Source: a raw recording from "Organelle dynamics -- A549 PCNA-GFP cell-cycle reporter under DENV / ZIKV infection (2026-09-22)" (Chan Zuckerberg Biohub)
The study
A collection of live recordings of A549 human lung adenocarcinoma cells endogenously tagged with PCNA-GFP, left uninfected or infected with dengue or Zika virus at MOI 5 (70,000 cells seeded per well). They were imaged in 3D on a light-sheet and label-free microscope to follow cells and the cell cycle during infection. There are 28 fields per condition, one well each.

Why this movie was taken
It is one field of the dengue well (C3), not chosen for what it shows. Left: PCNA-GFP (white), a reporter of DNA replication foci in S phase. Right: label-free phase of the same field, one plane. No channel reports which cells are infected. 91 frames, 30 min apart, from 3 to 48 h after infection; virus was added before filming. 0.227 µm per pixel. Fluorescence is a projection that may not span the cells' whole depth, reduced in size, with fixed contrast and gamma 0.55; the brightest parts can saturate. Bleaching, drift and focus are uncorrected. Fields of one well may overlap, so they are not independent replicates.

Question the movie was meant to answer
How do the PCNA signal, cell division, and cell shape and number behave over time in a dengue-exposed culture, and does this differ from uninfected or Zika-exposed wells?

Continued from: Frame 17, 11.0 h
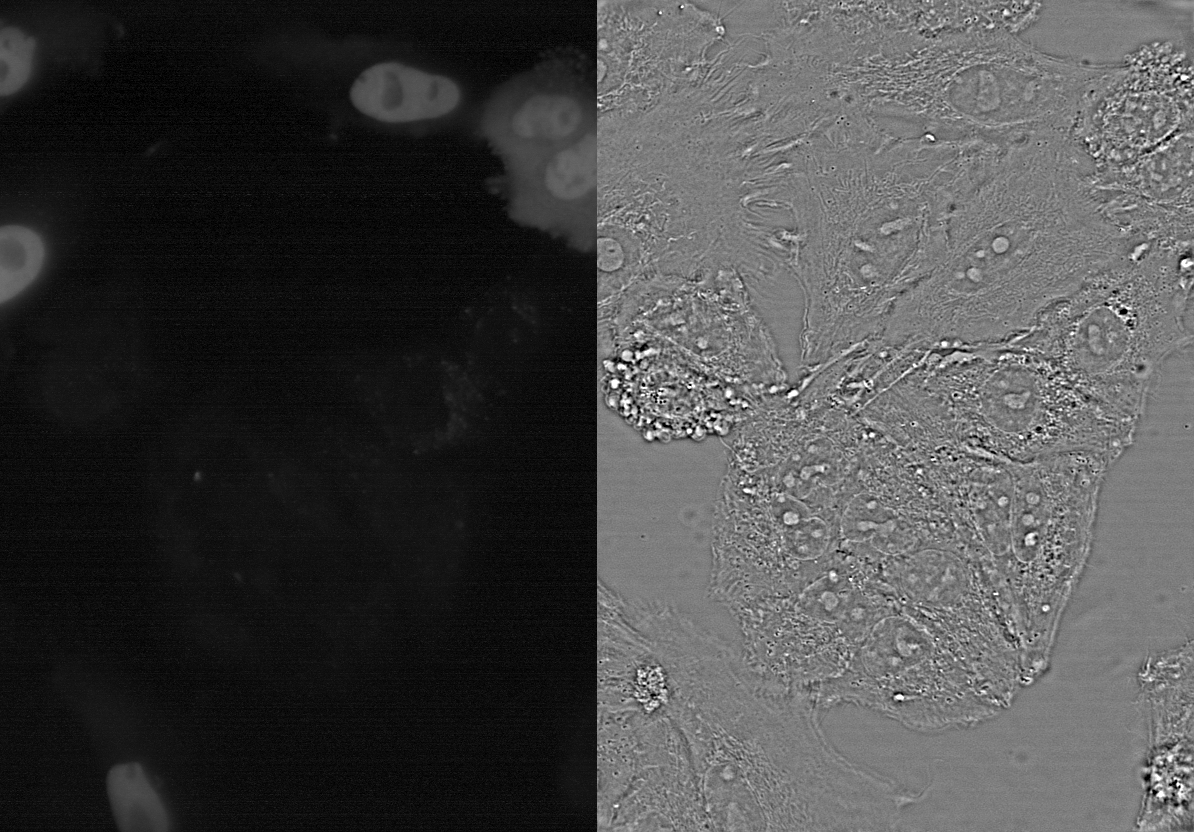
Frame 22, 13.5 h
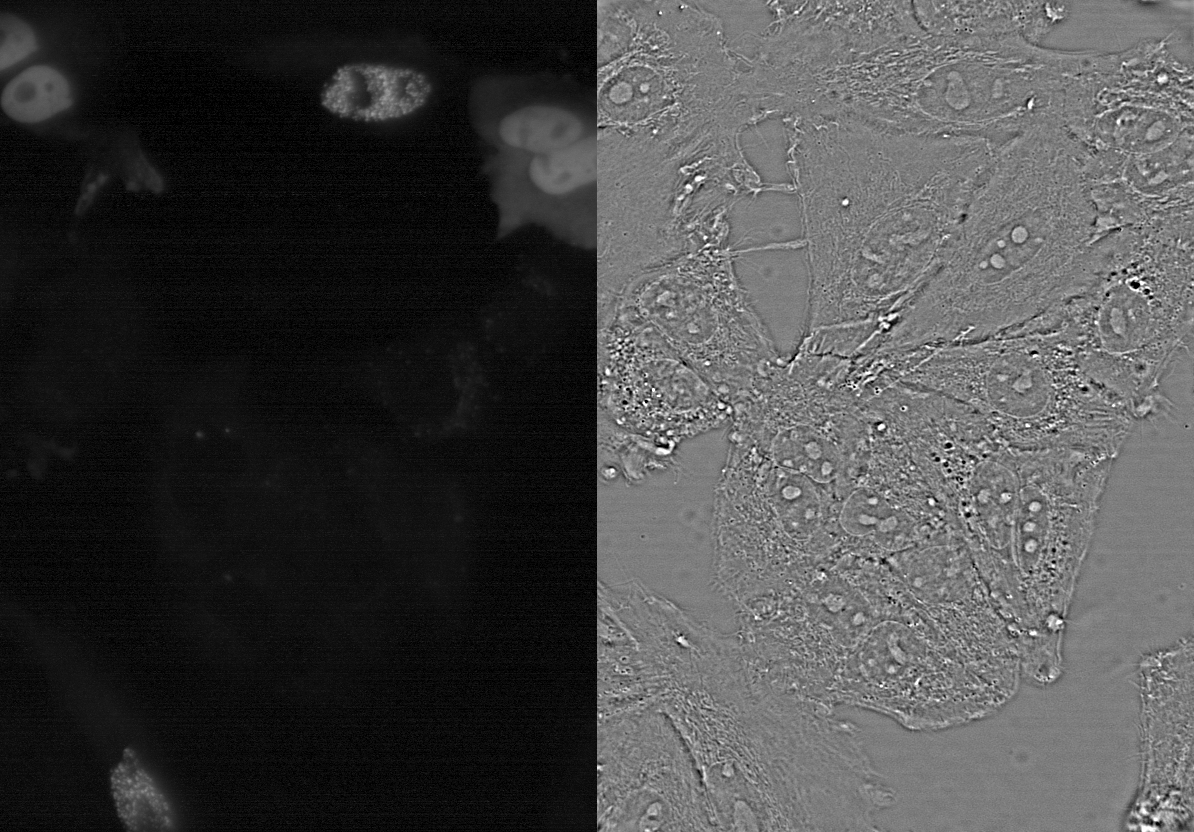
Two host cells begin replicating their DNA. The isolated cell's nuclear PCNA is smooth at 11.5 h and shows its first faint spots at 12.0 h; the tagged cell beside the daughters is still smooth then. By 12.5 h both nuclei are packed with fine foci, which persist through 13.5 h. Clamps are being loaded at early-S replication sites; that settles the G1-or-G2 question, since both were most likely in G1. Their nearly shared onset is probably coincidence. Exposure has not prevented S entry here, but neither cell's infection status is known.

The daughters flatten and their nuclei clear in phase while PCNA stays smooth, fitting continued G1 recovery. The large smooth nucleus leaves the field, and another tagged nucleus becomes visible near the upper-left pair of margins, without an observed division. The flat cell's edge there withdraws, leaving tethers across a widening gap, as PCNA-containing ruffles grow nearby.

The older blebbing cell has lost most of its blebs by 13.5 h, after ruffling its margin. Beads remain only along its free edge and nucleoli are clear inside, so it was recovering rather than dying.

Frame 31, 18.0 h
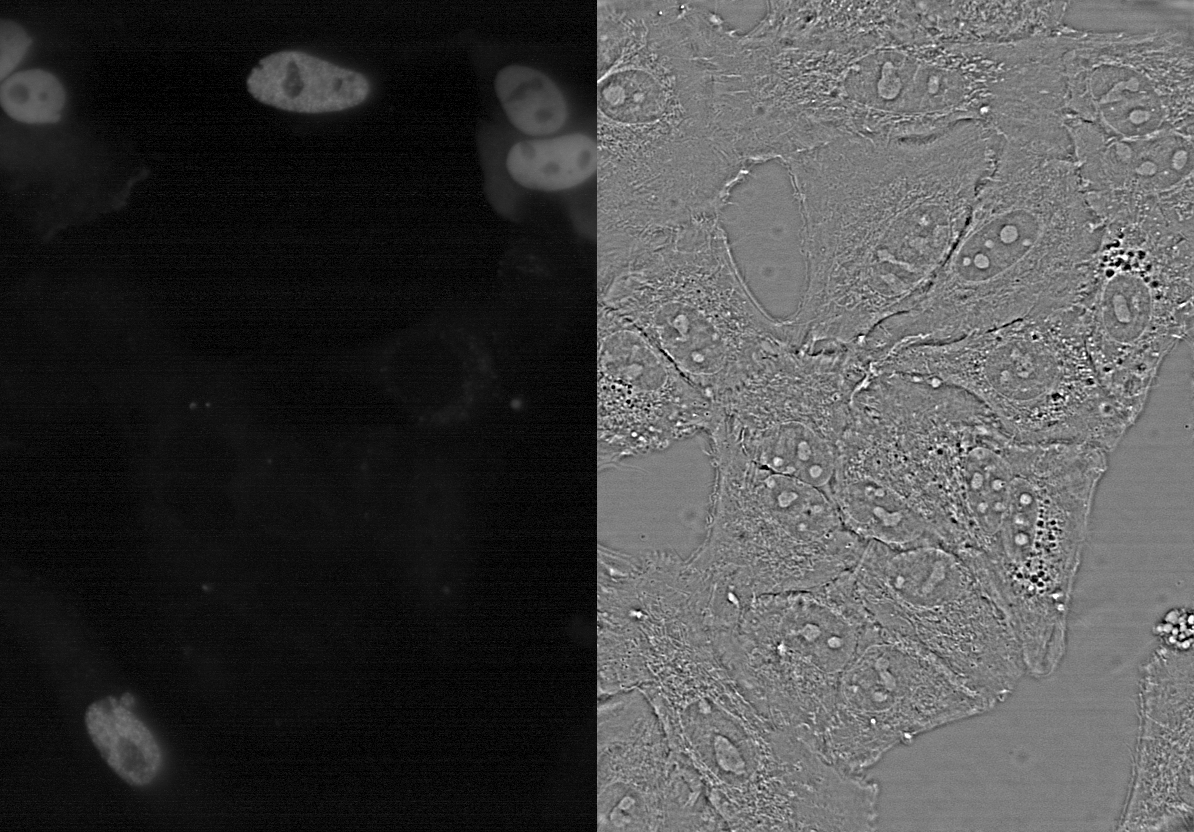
Both replicating cells load PCNA at many sites, but their foci fade rather than coarsen. The cell that lay beside the daughters keeps dense, fine foci until 17.5 h as its nucleus moves away, yet their contrast has fallen by about a third since 13.5 h; by 18.0 h they are abruptly softer over a diffuse signal. The isolated cell's foci soften sooner, to about half their early contrast by 16.0 h. Nucleolar edges stay sharp, so focus is an unlikely cause. Later replication normally gathers PCNA into larger, brighter foci (PMC5464964), and neither nucleus shows these, so replication may be slowing or its clamps unloading. The isolated nucleus again has a small PCNA-filled knob, so the earlier body was probably hidden rather than lost.

The daughters' nuclei separate and stay free of foci, consistent with G1. One becomes clearly brighter than its sister, through import, synthesis or a thicker nucleus.

The tethers across the gap disappear by 16.0 h, then neighbouring margins advance until they enclose it. Phase-dark vesicles crowd around nuclei in two cells, probably vacuoles, which is not specific to dengue. A clump of rounded bodies at the field's edge may be apoptotic remains, but no death was seen.

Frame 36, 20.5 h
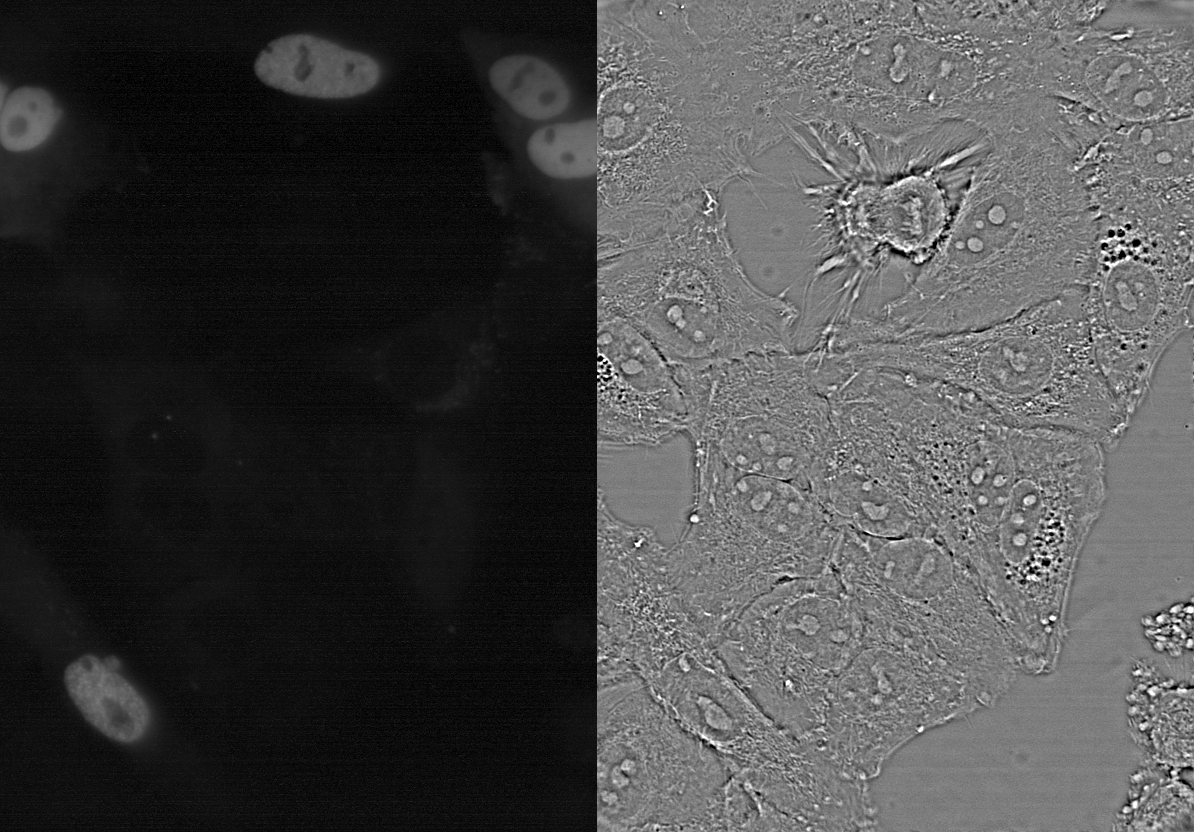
Two cells with almost no detectable PCNA-GFP enter mitosis, so these two are cycling rather than quiescent and probably lack tagged expression. The cell bordering the enclosed gap loses distinct nucleoli by 19.5 h, contracts to a polygon held by retraction fibres at 20.0 h, and by 20.5 h is smaller and waisted, with band-like material inside. This fits anaphase with an ingressing furrow, though chromosomes are not labelled. Cortical actomyosin and loosened adhesions probably drive the contraction, reopening space around it.

The flat cell at the field's edge is rounded at 20.0 h, and two blebbing bodies lie there by 20.5 h, most likely daughters. The older clump nearby persists.

The cell that once lay beside the daughters has lost its replication foci by 18.5 h, six hours after they appeared. Its PCNA is now almost as even as in neighbouring smooth nuclei, with nucleoli still sharp, so focus is not the reason. It either passed late S between frames or, more likely, stopped replicating before it. The isolated nucleus keeps a faint speckle. The daughters remain smooth, consistent with G1. Division continues in this exposed culture, but infection of these cells is unknown.

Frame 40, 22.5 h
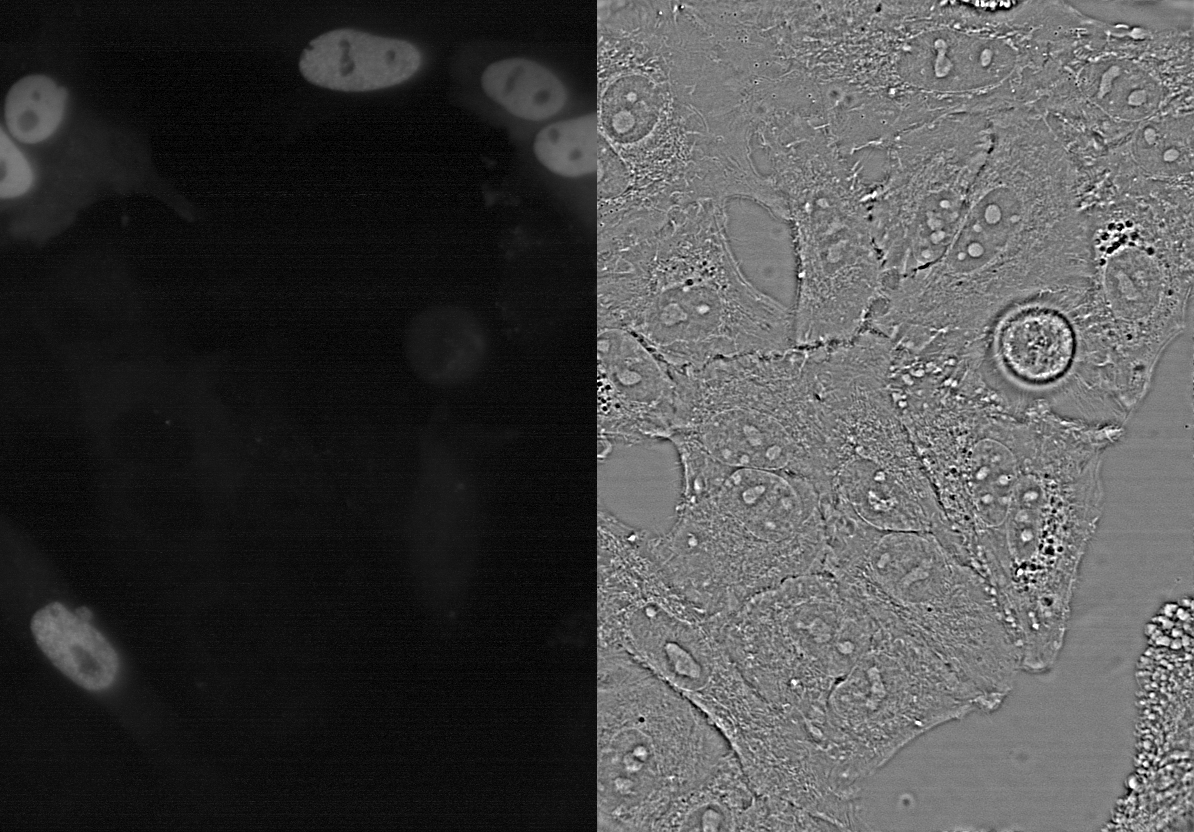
Division finishes in one untagged cell and probably begins in another. The waisted cell beside the gap has become two flattened daughters by 21.0 h, confirming the cytokinesis reading, and several small nucleoli are distinct in each by 21.5 h. As adhesions regrow, the daughters spread against their neighbours and shrink the gap.

Below them, a cell with very little PCNA-GFP draws in its margins at 22.0 h and is a smooth sphere by 22.5 h. Its faint fluorescence, previously excluded from the nucleus, now fills the cell, which fits mitotic rounding with envelope breakdown. The absence of blebs argues against apoptosis, but chromosomes are unlabelled.

The blebbing bodies at the field's edge broaden into one beaded mass; re-spreading daughters or dying cells both remain possible. The upper-left PCNA-positive cell extends a tapered process.

The nucleus that lost its foci by 18.5 h stays nearly smooth and undivided. The isolated nucleus is still faintly speckled ten hours after onset, and neither has shown the large foci of late S. The earlier daughters stay smooth. Nothing here shows a dengue block to division in the culture, but replication in these two cells looks incomplete.

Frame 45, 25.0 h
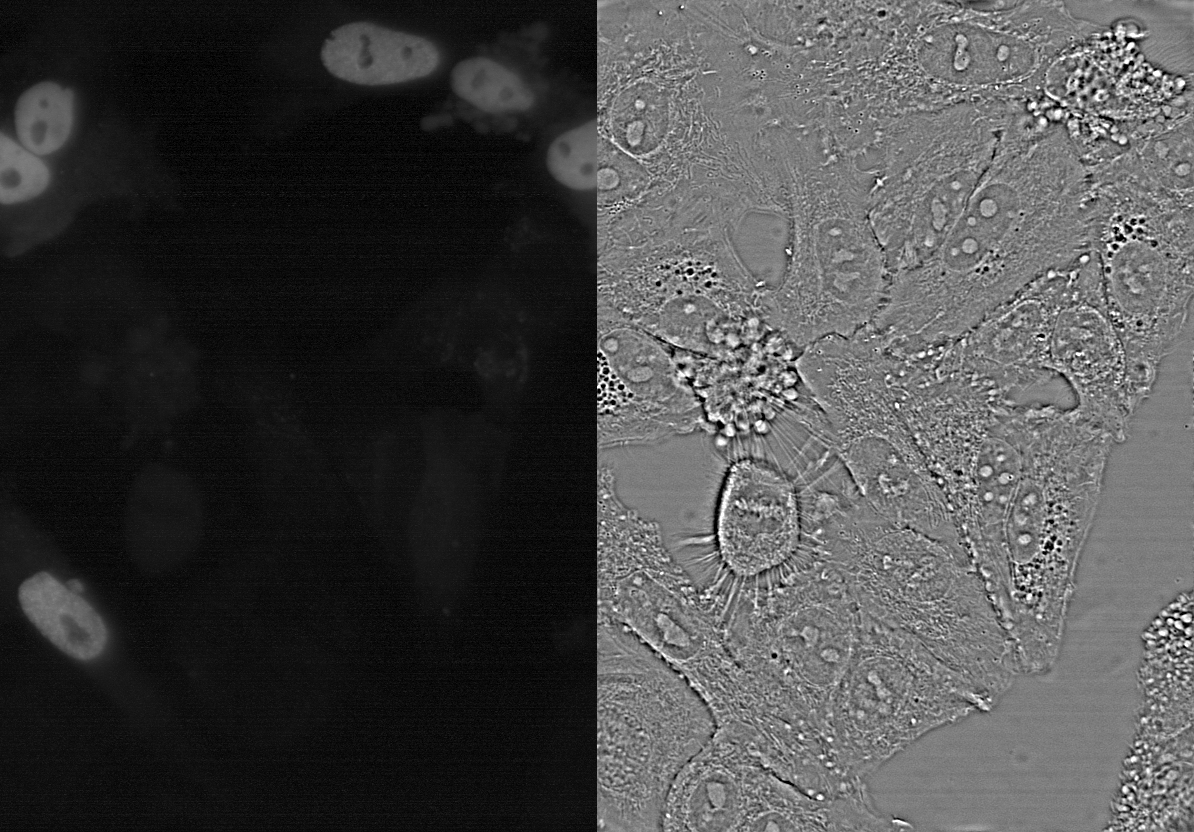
Two cells begin violent blebbing while division continues nearby, the first sign of possible widespread stress. Between 24.5 and 25.0 h, a cell with little PCNA-GFP collapses into a cluster of blebs, and one of the two tagged daughters born at 10.0 h, which have stayed side by side since, sheds its flat outline. Its nucleus shrinks but keeps PCNA and dark nucleoli, and faint PCNA enters the blebs. An intact nucleus argues against mitosis and fits early apoptosis, with contracting actomyosin tearing the membrane from its cortex. An earlier blebbing cell recovered, so death is unproven, and dengue, light stress or chance could explain it.

The rounded cell splits by 23.0 h, confirming mitosis, and its daughters spread by 23.5 h and show nucleoli later. Beside the collapsed cell, another rounds by 25.0 h on radiating retraction fibres, with a central band that is probably a metaphase plate.

The two cells that began replicating near 12.5 h still show no late-S foci: one nucleus stays smooth, and the isolated one's last speckle is fading.

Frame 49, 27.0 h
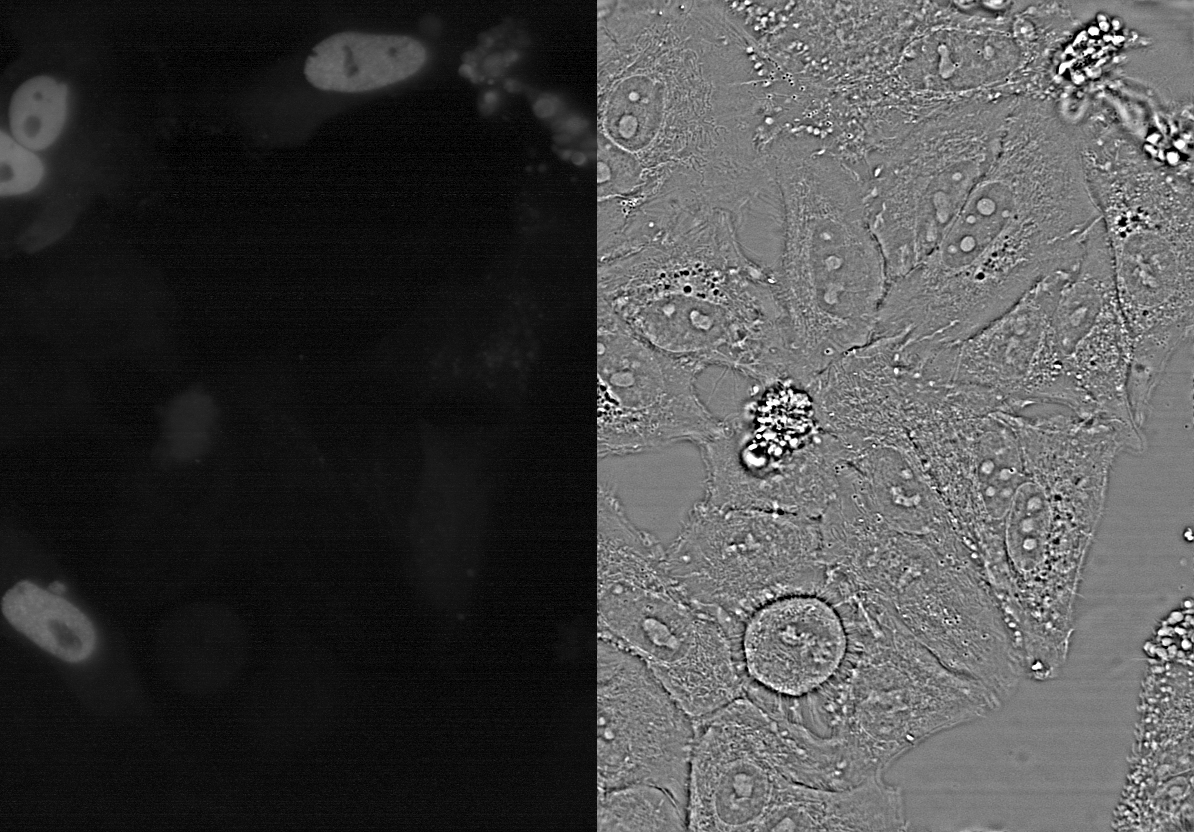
Cell death is now established in this culture, even as its neighbours keep dividing. The blebbing PCNA-positive cell loses its intact nucleus by 25.5 h, and PCNA becomes scattered through rounded fragments. Its sister still has a smooth nucleus with nucleoli at 26.0 h but is a string of PCNA-containing beads by 26.5 h. Such rapid fragmentation fits apoptosis, with caspases dismantling the nucleus and actomyosin contraction breaking up the cell. The untagged blebbing cell shrinks into a compact, refractile cluster without re-spreading, so it is probably apoptotic too. Dengue can kill A549 cells on this timescale, but light stress remains possible and infection is unmarked.

The metaphase-like cell has divided: two flat daughters share a new border by 26.0 h. Other cells round at the field's edges, and another is spherical by 27.0 h with a central chromosome-like mass, probably in mitosis.

The isolated nucleus has now faded to nearly the evenness of the smooth nuclei around it, 14.5 h after its foci appeared, and the other has been smooth since 18.5 h. Neither has shown the coarse foci that should close S phase, and neither has divided.

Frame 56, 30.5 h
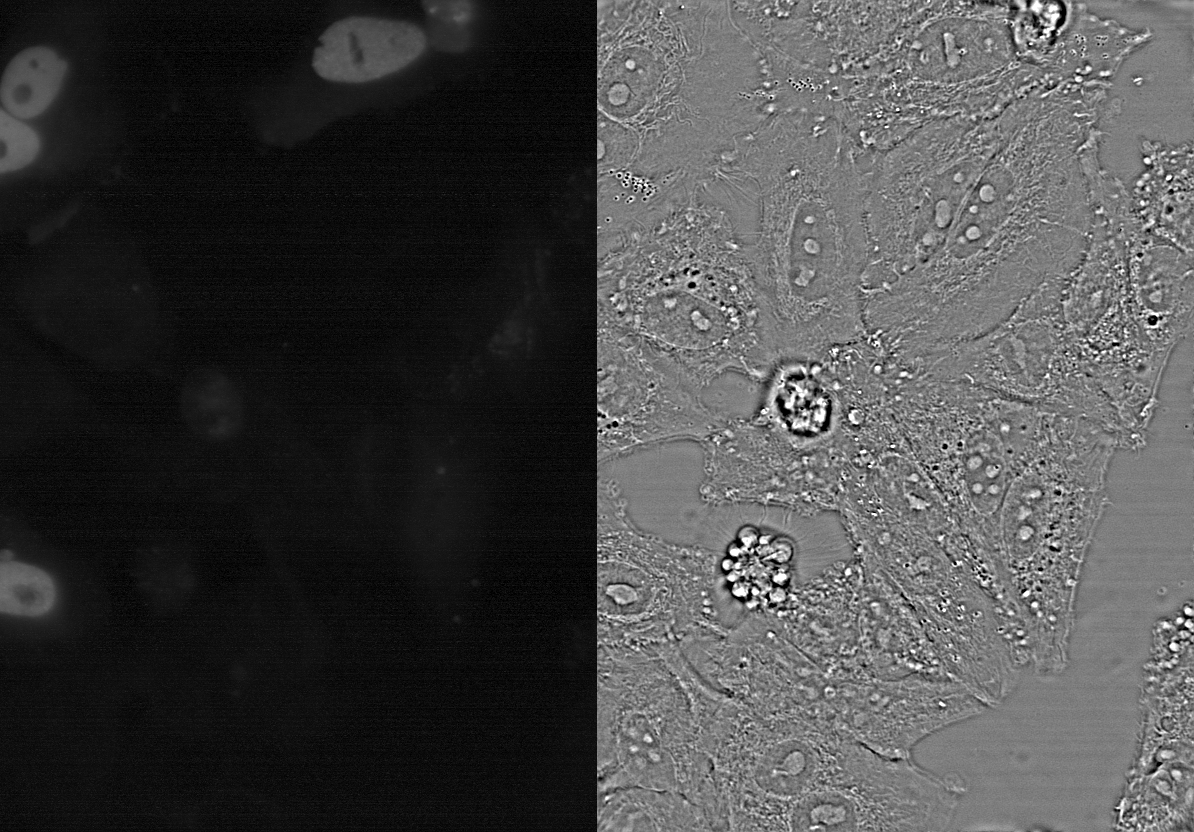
Division and death now run side by side in this culture. The rounded cell finishes mitosis, leaving two angular, flattening daughters by 27.5 h. Just below them another untagged cell is a sphere at 28.0 h and has flattened by 29.0 h, probably into two daughters. A third rounds at the right edge at 28.0 h, but its outcome is unclear.

A newly affected cell, between the earlier central corpse and these daughters, breaks into blebs at 30.0 h. By 30.5 h it is a tight cluster of spheres, and its withdrawal opens a gap. This fits apoptosis, although recovery has not been excluded. It may come from a recent division, but its lineage is unclear.

The central corpse and the PCNA-containing fragments condense from bleb clusters into compact bodies by about 29.0 h, without re-spreading, which supports their death. Clearance by neighbours is possible but not shown.

Both cells that began replicating near 12.5 h now have smooth nuclei and remain undivided. They may have stopped with their DNA partly copied, or entered G2 after a late S that fell between frames. Dengue remains a plausible but unproven cause of the deaths.

